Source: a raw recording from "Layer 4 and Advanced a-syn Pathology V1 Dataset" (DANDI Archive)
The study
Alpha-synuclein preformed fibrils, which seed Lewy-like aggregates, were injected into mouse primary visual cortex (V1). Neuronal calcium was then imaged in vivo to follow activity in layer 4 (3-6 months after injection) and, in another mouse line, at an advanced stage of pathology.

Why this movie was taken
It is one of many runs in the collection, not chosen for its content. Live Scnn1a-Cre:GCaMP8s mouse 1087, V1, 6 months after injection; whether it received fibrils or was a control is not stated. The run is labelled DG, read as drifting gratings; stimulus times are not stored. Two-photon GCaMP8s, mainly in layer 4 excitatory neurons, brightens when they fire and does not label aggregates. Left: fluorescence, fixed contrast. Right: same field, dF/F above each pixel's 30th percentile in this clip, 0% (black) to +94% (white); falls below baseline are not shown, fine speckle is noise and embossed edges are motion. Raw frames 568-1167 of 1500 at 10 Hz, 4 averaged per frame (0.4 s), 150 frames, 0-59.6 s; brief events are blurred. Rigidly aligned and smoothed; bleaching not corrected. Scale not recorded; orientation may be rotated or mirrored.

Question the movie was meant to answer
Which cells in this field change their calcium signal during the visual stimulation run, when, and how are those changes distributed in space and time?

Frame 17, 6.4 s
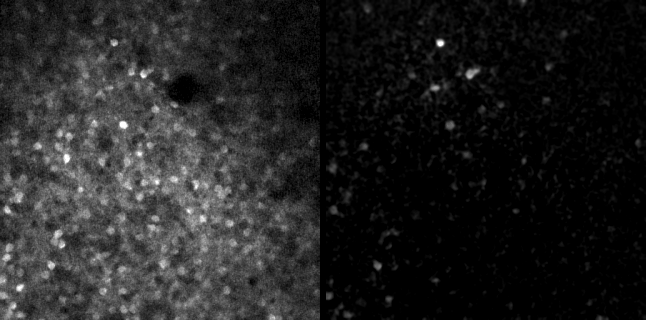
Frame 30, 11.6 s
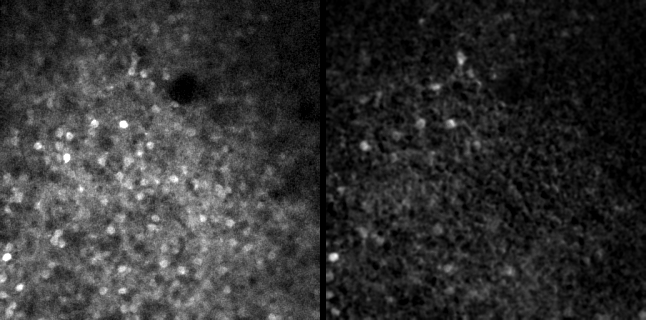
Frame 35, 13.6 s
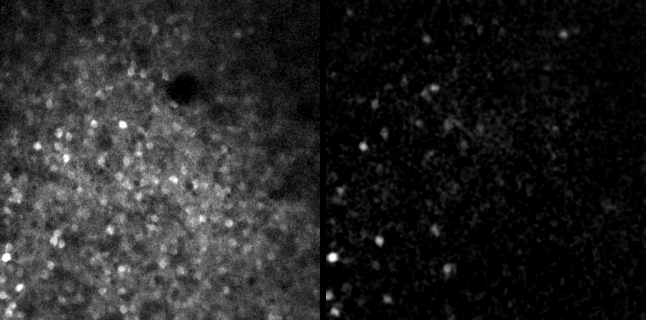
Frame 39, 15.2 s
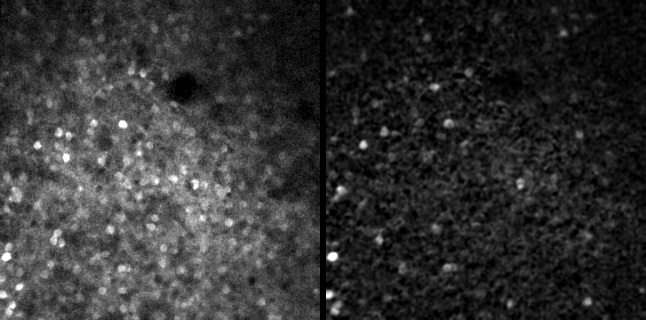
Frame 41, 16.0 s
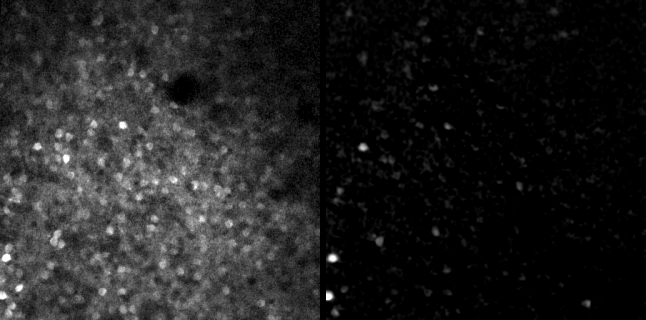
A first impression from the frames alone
Touching edge neurons fire together early, then hold long plateaus one after the other. Seen: at 1.6-3.2 s two abutting edge somata are both raised, so they are separate cells. One then holds the long elevation from about 10 to 25 s. The other is strongly raised from about 33 to 40 s, dipping near 37 s, while the first is not clearly raised. The central cell lies at the same place at 0.0 and 32.0 s, so lasting lateral displacement does not explain the switch. Established: GCaMP8s decays far faster than these plateaus. Inference: repeated spiking driven by different stimuli or by slowly changing local input is likely; competition between neighbours is possible but not shown. Both lie near the crop edge, where registration errors and focus drift matter more.

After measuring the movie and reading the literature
Neighbouring neurons stay active at different times
Two touching nerve cells in mouse visual cortex brightened together at first, then each stayed bright for many seconds at a different time; this needs no link between them, though what drives each cell was not tested.

Layer 4 neurons in mouse visual cortex often differ from their neighbours in what drives them, so touching cells active at different times are expected. What drives these two could not be tested: stimulus times, treatment and unclipped raw data are missing.

What is seen concerns one pair in one clip. Two somata about 10 px apart are separately visible throughout. Both rise at 0.8-3.2 s (r = 0.92), too strongly in the second cell for bleed-through. The lower cell, A, is then raised from about 9 to 27 s; the upper cell, B, switches on within one frame at 32.4 s and stays high to 41 s, with a dip at 36.8 s that motion may deepen. Shifts are at most 0.5 px, quiet tissue looks nearly the same in the two plateaus and eleven quiet somata nearby change by 5% or less on average. A's slow fall does follow a focus-drift measure (r = -0.66), so drift may contribute there, but not to B's abrupt onset. Averaging could merge bursts into plateaus, and the baseline and capping distort amplitude, but neither makes the order of the two cells.

The simplest account is that each cell follows its own input. The pair's correlation of -0.20 is ordinary under time shifts (p = 0.25), and 18 touching pairs are no more opposed than 2,084 distant ones. Gratings are not required for long plateaus: they occur in 59 of 136 active cells in a spontaneous run from another mouse, against 16 of 84 here.

Several measurements go the other way. For plateaus of 8 s or longer, 15 of 17 near pairs do not overlap, against 60% of 2,261 distant pairs, pooled; shuffling positions within each movie gives no significant excess (all p >= 0.07), but near pairs sit above the shuffled mean each time. The pairs share cells, are few, and surround subtraction may bias them. A is 19% lower in B's plateau than just before, though 25% of active cells fall as much. A has a distant partner beyond chance, B does not. Competition therefore stays possible, without support strong enough to prefer it.

The nearest paper opened describes diverse tuning with weak clustering among V1 neighbours. One pyramidal cell's firing affects under 1% of layer 2/3 neighbours, and a fibril study elsewhere in cortex found unaltered calcium kinetics. No paper on this dataset was found. The observation is correct; the hand-off is most likely two independent time courses, and only this pair's description is new.

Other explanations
1) Local competition or neighbour suppression: about 0.10. For: A is 19% lower in B's plateau than just before it, about 254 to 204 in A's half facing away from B; near-pair excess of non-overlap at 8 s (15/17 versus 60%); A-B r becomes -0.29 after removing drift and time. Against: 25% of active cells fall as much or more across B's onset; A had been falling for about 9 s; the cells were co-active early; per-movie shuffles are not significant. No perturbation, so mechanism untested.
2) Focus drift or displacement exchanging two cells: about 0.04 for the whole switch, about 0.3 as a contributor to A's slow decline. For: drift-axis correlation of A. Against: B's one-frame onset, B uncorrelated with the axis (-0.04), stable centroids, flat quiet somata.
3) Abnormally slow calcium from fibril pathology: about 0.05; cannot be tested as treatment is unknown. B's fall has an apparent tau of about 1.5 s, slower than the indicator, which tapering firing or capping can also give.
4) Shared field-wide event or neuropil at 0.8-3.2 s: possible for part of the joint rise; other edge cells rise too. Bleed-through alone is excluded by size.

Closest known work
Nearest opened: PMC4974656 (passages): in mouse V1, tuning is diverse among neighbours with weak clustering (length constant about 38 um). Same: touching cells with different drive are expected. Differs: tuning measured with known stimuli; here there are no stimulus times and single plateaus. What is left as new: only the description of this one pair.
PMC10060165 (opened, passages): jGCaMP8 kinetics and V1 grating responses; sub-second decay in the fly test. No neighbour hand-off in the passages read.
PMC8643497 (opened, passages): after fibril seeding, cortical transients are larger with unaltered kinetics; other area, injection site and indicator.
PMC5911487 (opened, passages): stimulating one V1 pyramidal cell affects under 1% of L2/3 neighbours; it did not image L4-to-L4 effects.
PMC5078743 (abstract only): salt-and-pepper mixing with weak minicolumn clustering.
PMC7604497 (abstract only): feature-specific suppression between V1 excitatory neurons, the closest competition idea.

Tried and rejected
Rejected: lateral displacement; one cell sampled twice; whole-plane focus change as the whole cause; bleed-through as the cause of the joint early rise. Not rejected: focus as part of A's decline; a weak excess of non-overlap in near pairs. Withdrawn from the first draft: that B's distant partners show a functional group (p = 0.19), and that non-overlap is fully ordinary at every criterion. Not run: spike inference on raw data and alignment to stimuli (data absent).
Projection and averaging: 4-frame averaging (0.4 s) can merge brief bursts into a smooth plateau but cannot make 10-17 s elevations or their order. The 30th-percentile baseline within this excerpt and zero clipping can hide weak activity between plateaus and exaggerate A's silence; the raw panel shows the same order. A 60 s excerpt shows about one long episode per cell, so it can make a hand-off by chance. Motion in other5 and other3 was <= 0.5 px.

